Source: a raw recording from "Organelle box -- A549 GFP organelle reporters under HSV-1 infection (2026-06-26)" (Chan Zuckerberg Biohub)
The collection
Live A549 human lung adenocarcinoma cells, each well carrying one GFP-tagged organelle marker, were filmed uninfected or infected with mCherry-tagged herpes simplex virus 1 (HSV-1) at MOI 3. For this marker there are 9 uninfected fields (well A3) and 32 infected fields (wells B3, C3). Fields of one well may overlap and are not independent replicates.

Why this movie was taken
It is one uninfected control field, for comparison with infected wells; it was not chosen for what it shows. Top left: GFP-tagged SLC3A2, marking plasma membrane, as a maximum projection that may not span the cells' whole depth. Top right: label-free phase reconstructed from brightfield, one plane. Bottom left: the virus's mCherry channel, one plane; no virus was added here. Bottom right: Hoechst (DNA), one plane. Seven frames at 0, 3, 6, 9, 12, 15 and 18 h after virus was added to the infected wells; 0.352 µm per pixel; spinning-disk confocal. Cells can move, divide or detach unseen between frames. Display uses fixed contrast and gamma 0.7, so the brightest parts can saturate; bleaching, drift and focus are uncorrected.

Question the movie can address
Without virus, what happens over 18 h to the cells' number, shape and arrangement, their SLC3A2 signal and their nuclei?

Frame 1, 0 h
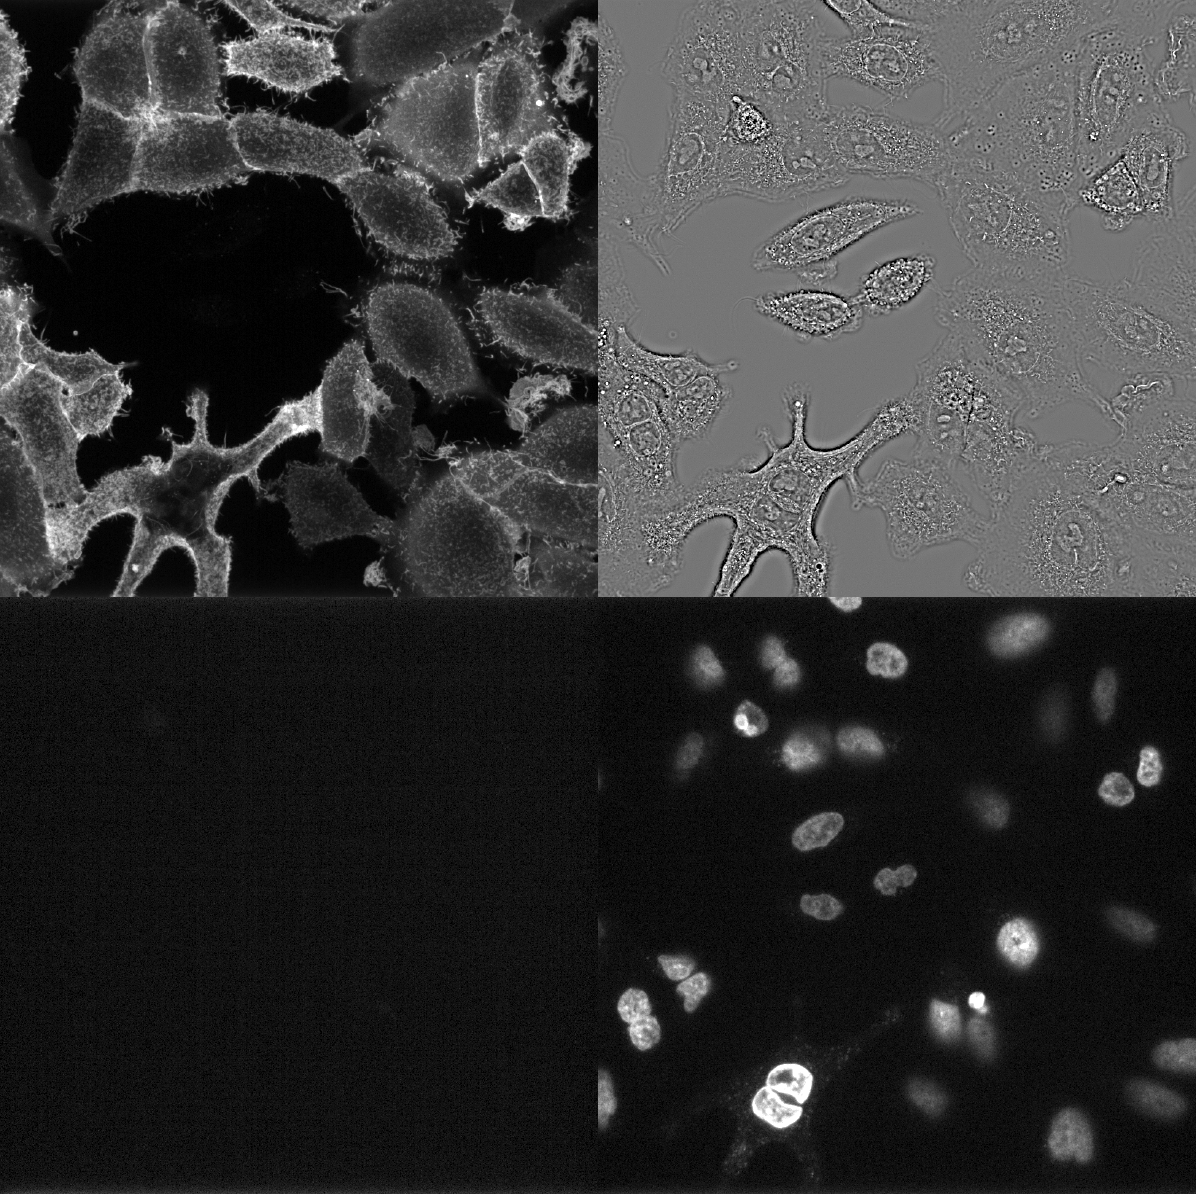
These are A549 cells, a lung adenocarcinoma line that grows as a spreading epithelial sheet. SLC3A2 (CD98 heavy chain) is a single-pass glycoprotein known to carry amino-acid transporters such as LAT1 and xCT to the cell surface and to support integrin signalling (PMC10562705), so its GFP tag reports membrane shape and how much tagged protein each cell holds. With no virus added, this field shows how growth, movement and 18 h of imaging alone change the cells.

The culture is now subconfluent, with about thirty-five nuclei, counting those cut by the field's edge, in loose islands around open substrate. SLC3A2 covers the cell surfaces, is strongest where neighbours press two membranes together, and outlines many fine projections at free edges, probably filopodia, microvilli and retraction fibres. Expression is uneven: three spindle-shaped cells in the gap have nuclei and clear phase outlines but almost no SLC3A2 signal, so they probably lack the tag or express it very weakly. Two of them touch at their tips and may be recent daughters.

One large, branched cell holds two closely apposed nuclei with intense Hoechst signal, suggesting failed cytokinesis or fusion, perhaps with extra DNA. It is not alone: a cell in the island above the gap also holds two apposed nuclear bodies within one SLC3A2 outline, at ordinary Hoechst brightness. A shrunken, phase-dense cell with clumped chromatin and a separate compact DNA body suggest some background death. No mitotic figure is evident, and the mCherry channel is essentially empty, as expected.

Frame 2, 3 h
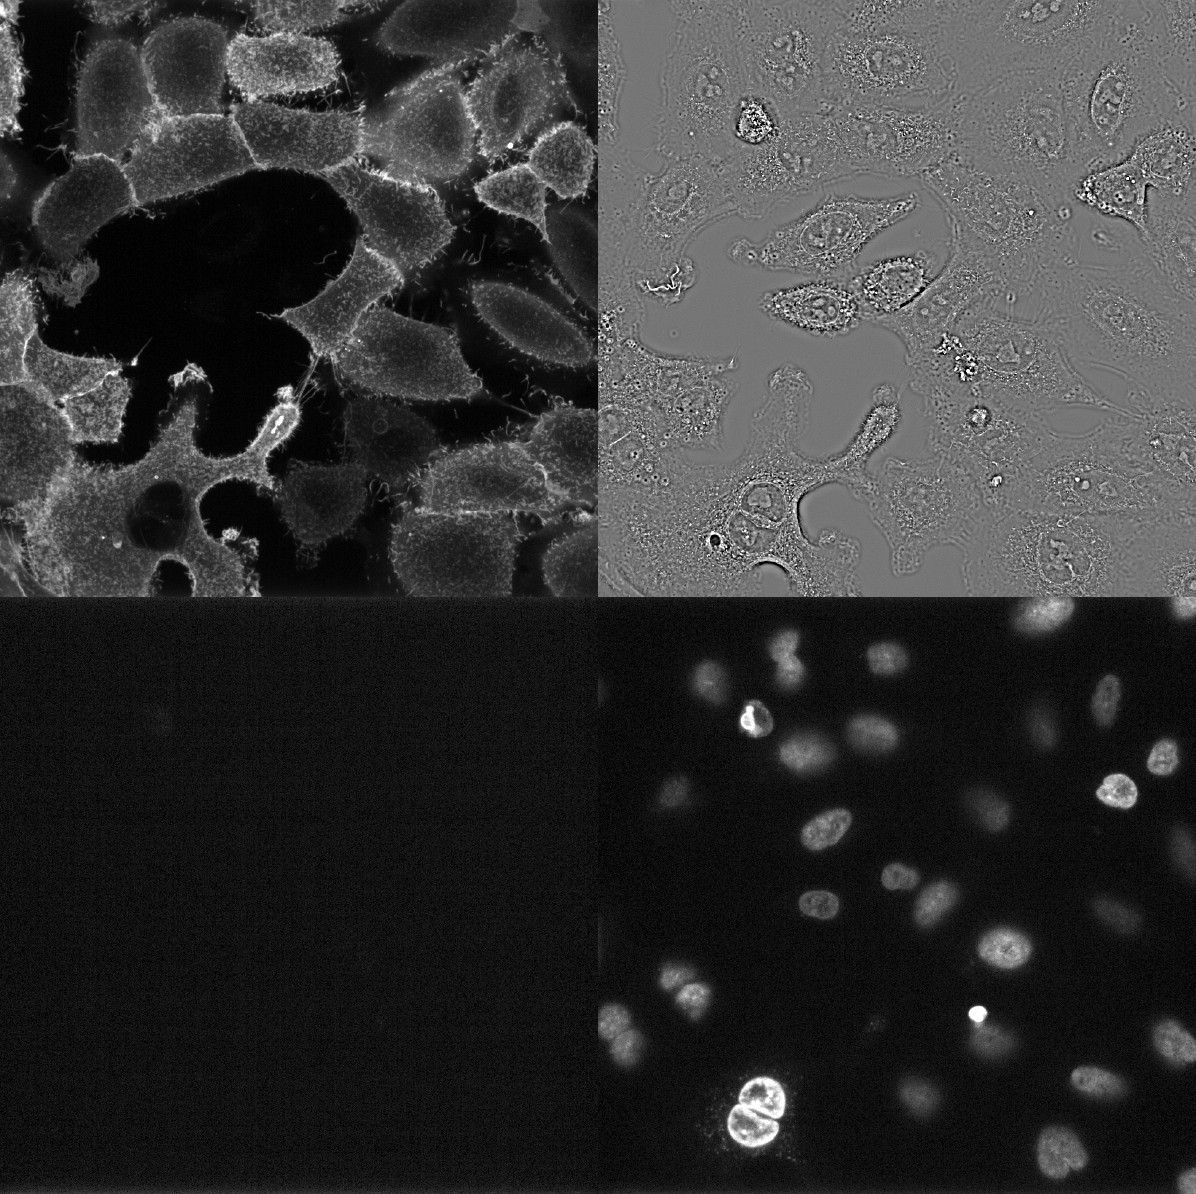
The cells are migrating and remodelling their contacts rather than multiplying: about thirty-five nuclei remain and no mitotic figure is visible. The binucleate cell has exchanged its thin arms for a broad sheet spreading toward its neighbours, while its two nuclei stay paired. Actin-driven protrusion with contraction of the older arms would explain this. The adjacent elongated cell appears to have moved about 40 µm, roughly two nuclear lengths, to the gap edge, joining two others there; fine SLC3A2-positive strands still span the opening toward the shortened arm, probably retraction fibres.

The four-cell cluster has loosened as one member moved outward, and its brightest junction has opened, so these contacts are labile. SLC3A2 remains at the surface; its dark zone over the paired nuclei probably means the projection missed the top membrane.

The three SLC3A2-dim cells barely moved and remain dim. The shrunken cell persists, without clear spread of death. The compact DNA body lies over a weakly labelled cell, and a ring of SLC3A2-positive membrane about 5 µm across sits against it; this could be a wrapping by the host cell or the dead fragment's own membrane. mCherry stays empty.

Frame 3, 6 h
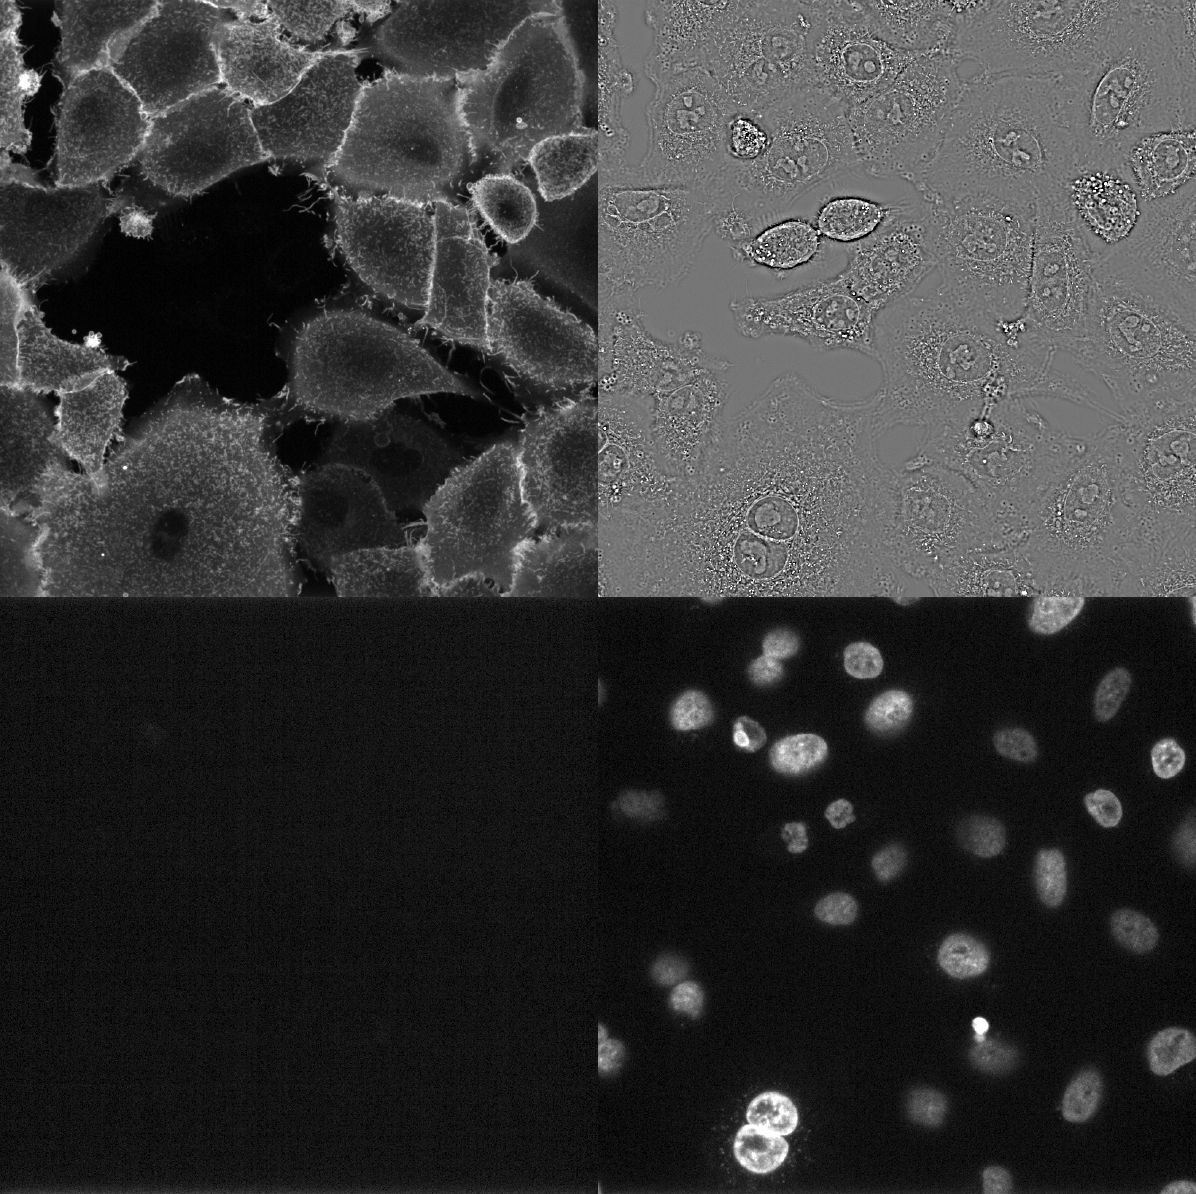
The culture is now proliferating as well as moving. One SLC3A2-dim cell in the gap has divided: its single large interphase nucleus at 3 h has been replaced by two small, lobed nuclei in a pair of rounded cells joined at a narrow point. Mitosis therefore began and nearly finished within the interval, and the daughters are probably in late cytokinesis or early G1, re-forming their nuclei before respreading. Both remain SLC3A2-dim, which fits inherited low expression. The other two dim cells still touch.

The binucleate cell has filled its concave bays and become a broad disc with its nuclei still paired. The dark zone over them has shrunk, as expected if spreading flattened the cell enough for the projection to capture more of its top membrane. A neighbour has advanced into the gap with a broad front and tapering tail, polarised for migration, while the elongated edge cell seems to have moved back between neighbours. The phase-dense cluster member has rounded up, but its chromatin is not condensed. mCherry stays empty.

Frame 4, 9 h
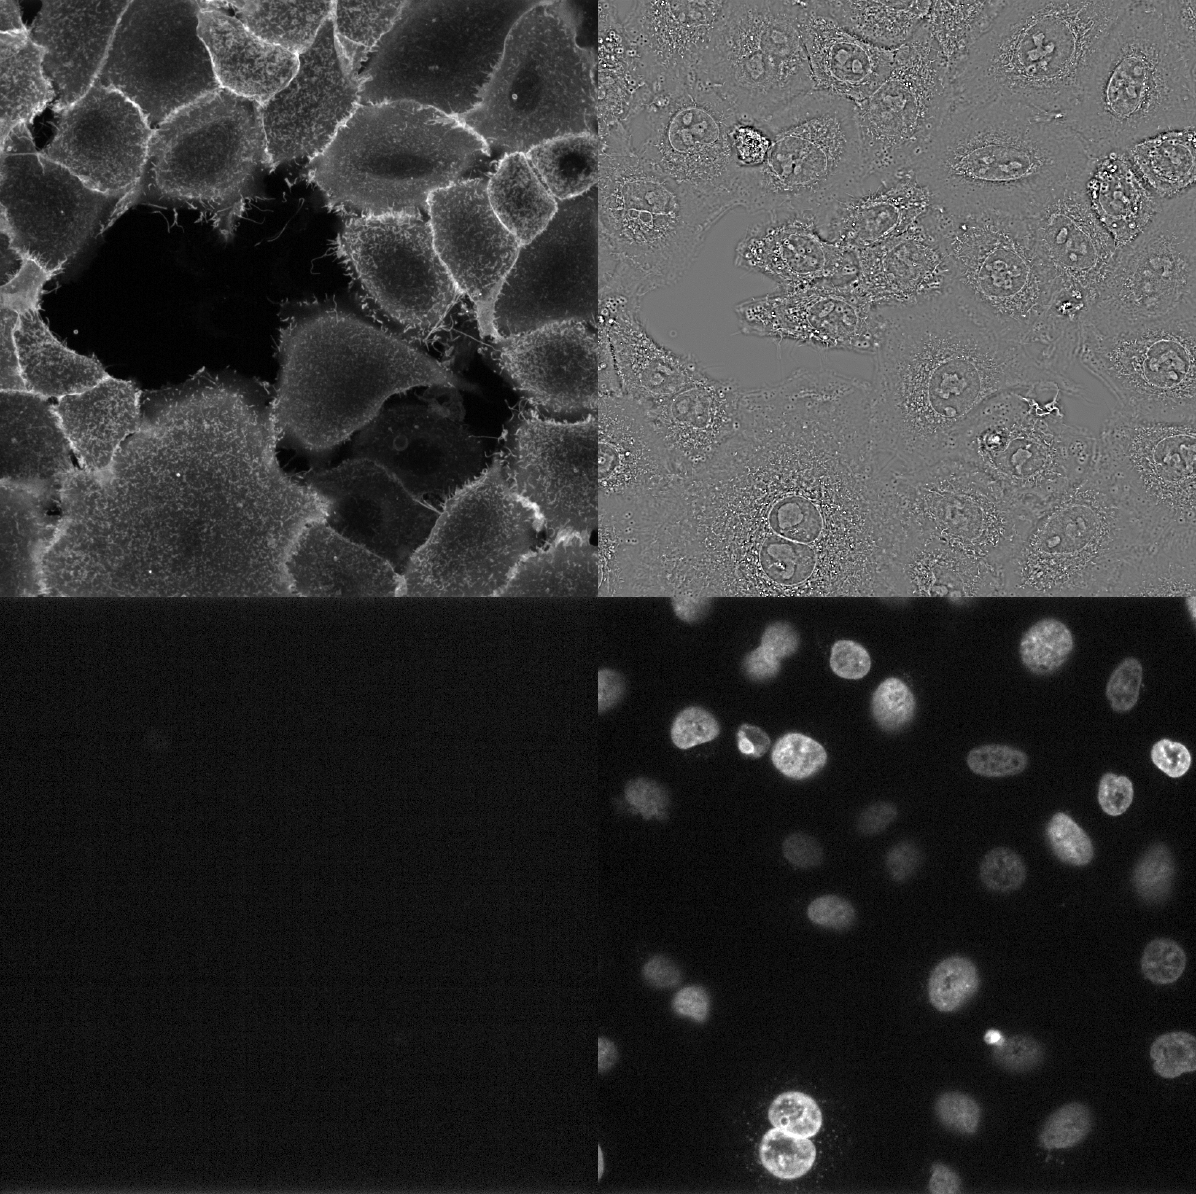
The new daughters have completed mitotic exit and respread, so this division was productive. Their small, lobed nuclei have become smooth ovals and the rounded bodies have flattened, as expected when chromatin decondenses and adhesions re-form in early G1. Their fainter Hoechst signal fits decondensation, though nuclei leaving the focal plane could contribute. With the other two dim cells they form a group of four, still SLC3A2-dim, with tapered tips reaching into the gap.

The rounded cluster member has flattened again with one nucleus and regained SLC3A2-rich contacts with its neighbours, so its rounding was transient and not visibly a division. Elsewhere, cells have closed a smaller opening between islands, while the main gap persists. A cell above it has widened, and its nucleus has lengthened along the same axis, probably through cytoskeletal tension.

The dark zone over the binucleate cell's nuclei has gone, consistent with further flattening. The shrunken cell persists; no new mitosis or mCherry signal is evident.

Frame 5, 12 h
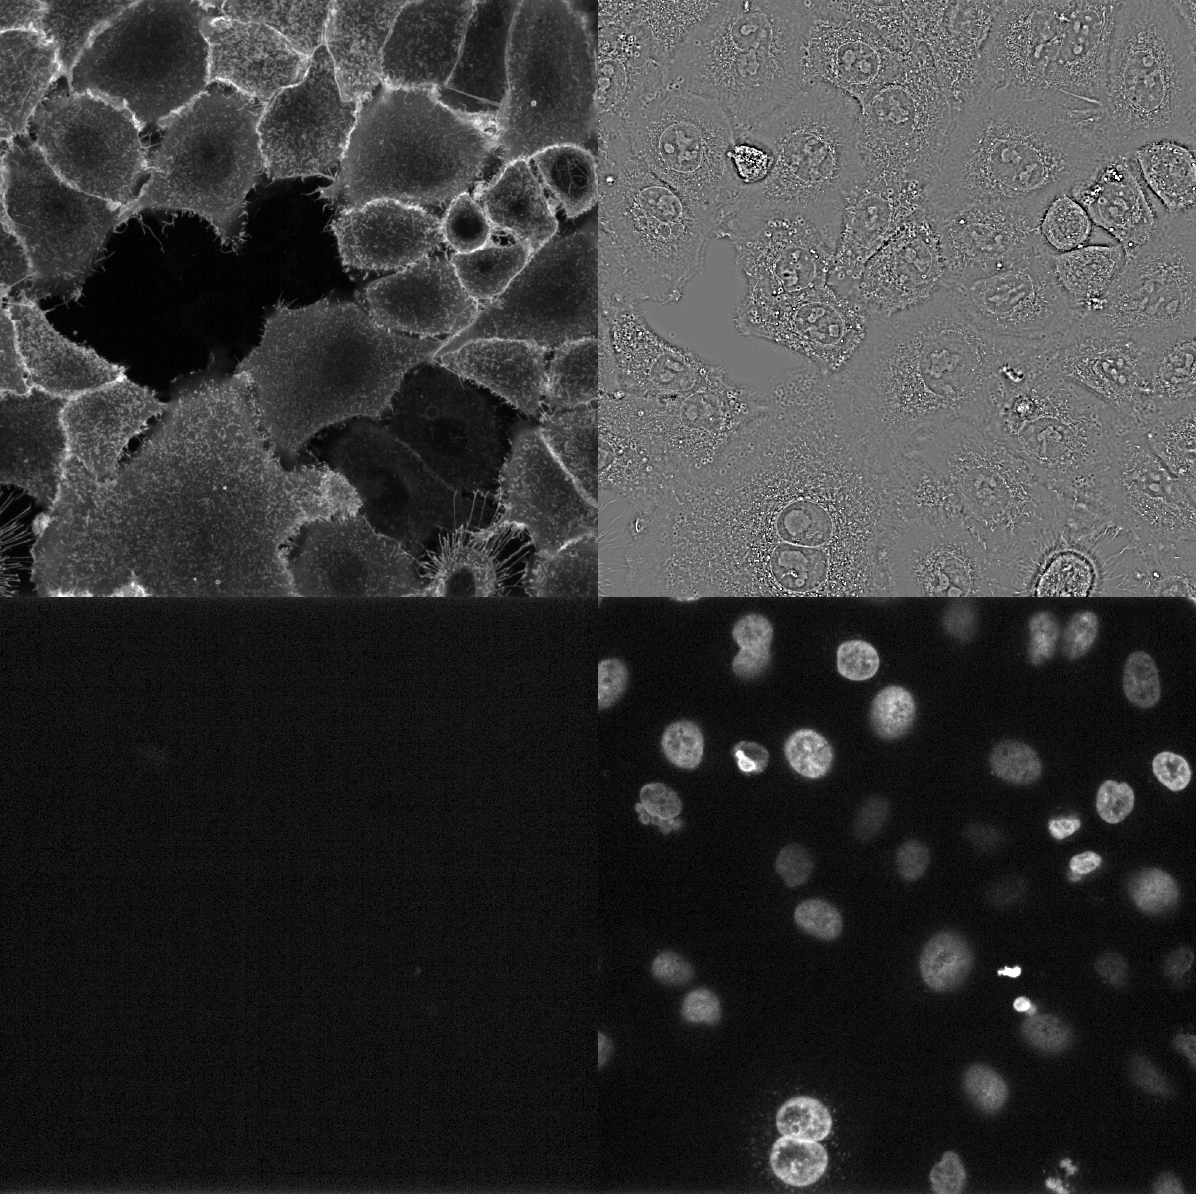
The culture has entered its most active spell of division so far, although the field's total rises only from just under to just over forty nuclei, probably because cells also cross its edges. Beside the gap, two small bright nuclei in compact, touching cells replace one nucleus, so these daughters are probably re-forming nuclei in early G1. Two other cells close by are each replaced by two flatter cells with a new SLC3A2-rich border, suggesting earlier divisions within the interval. Two more probable daughter pairs lie nearby. This is plausible for an asynchronous culture dividing about once a day.

One spread cell at the field's edge has rounded up with clumped chromatin, probably in mitosis; its SLC3A2-positive retraction fibres remain tethered where it had spread, which could guide respreading. On the far side of the gap, one interphase nucleus now shows several small DNA lobes along one flank, possibly micronuclei or nuclear blebs, which sharper focus may have helped to reveal.

Advancing cells and new daughters have narrowed the openings. The stretched nucleus above the gap has rounded as its cell broadened, so that strain was reversible. A second compact DNA body appears within phase-dense debris, possibly only drifting into focus. The SLC3A2-dim cells stay dim, and mCherry stays essentially empty.

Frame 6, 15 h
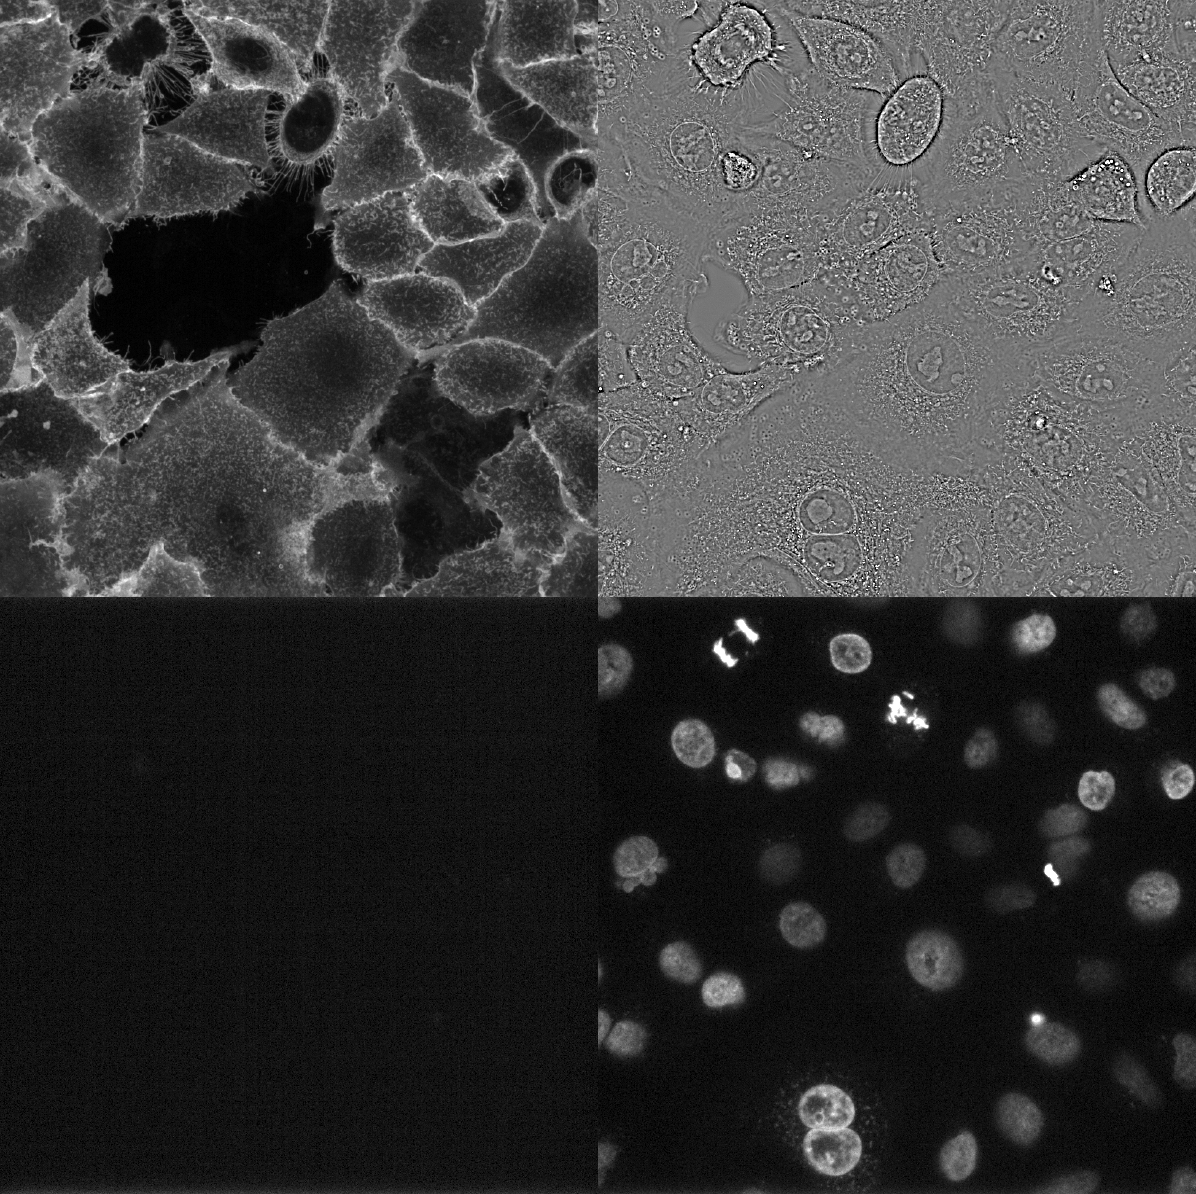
Proliferation continues, with nuclei now approaching fifty and cells caught in different stages of mitosis. One rounded cell is in late anaphase: its chromosomes form two parallel plates within one body tethered by SLC3A2-rich retraction fibres. A faint DNA strand between the plates may be a lagging or bridging chromosome. This cell had carried two apposed nuclear bodies within one SLC3A2 outline, so a probably binucleate or deeply cleft cell has entered mitosis and built a two-poled division; in other cancer lines most binucleate cells also enter mitosis (PMC3208627). Nearby, a smooth oval cell has scattered, condensed chromosomes, probably in prometaphase. Two other cells, one bordering the gap and one farther from it, have each given way to a pair with separate nuclei and a new SLC3A2-rich border.

The bright daughter nuclei seen at 12 h have enlarged and dimmed as their cells flattened, fitting decondensation in G1. The rounded cell at the field's edge has been replaced by flattened cells, so it probably completed mitosis.

The SLC3A2-dim cells have spread over much of the remaining bare substrate; phase shows only a small opening within the larger unlabelled region. The nucleus with a cluster of small lobes keeps them. A small dark patch has reappeared in the SLC3A2 layer over the large binucleate cell's nuclei. mCherry remains essentially empty.

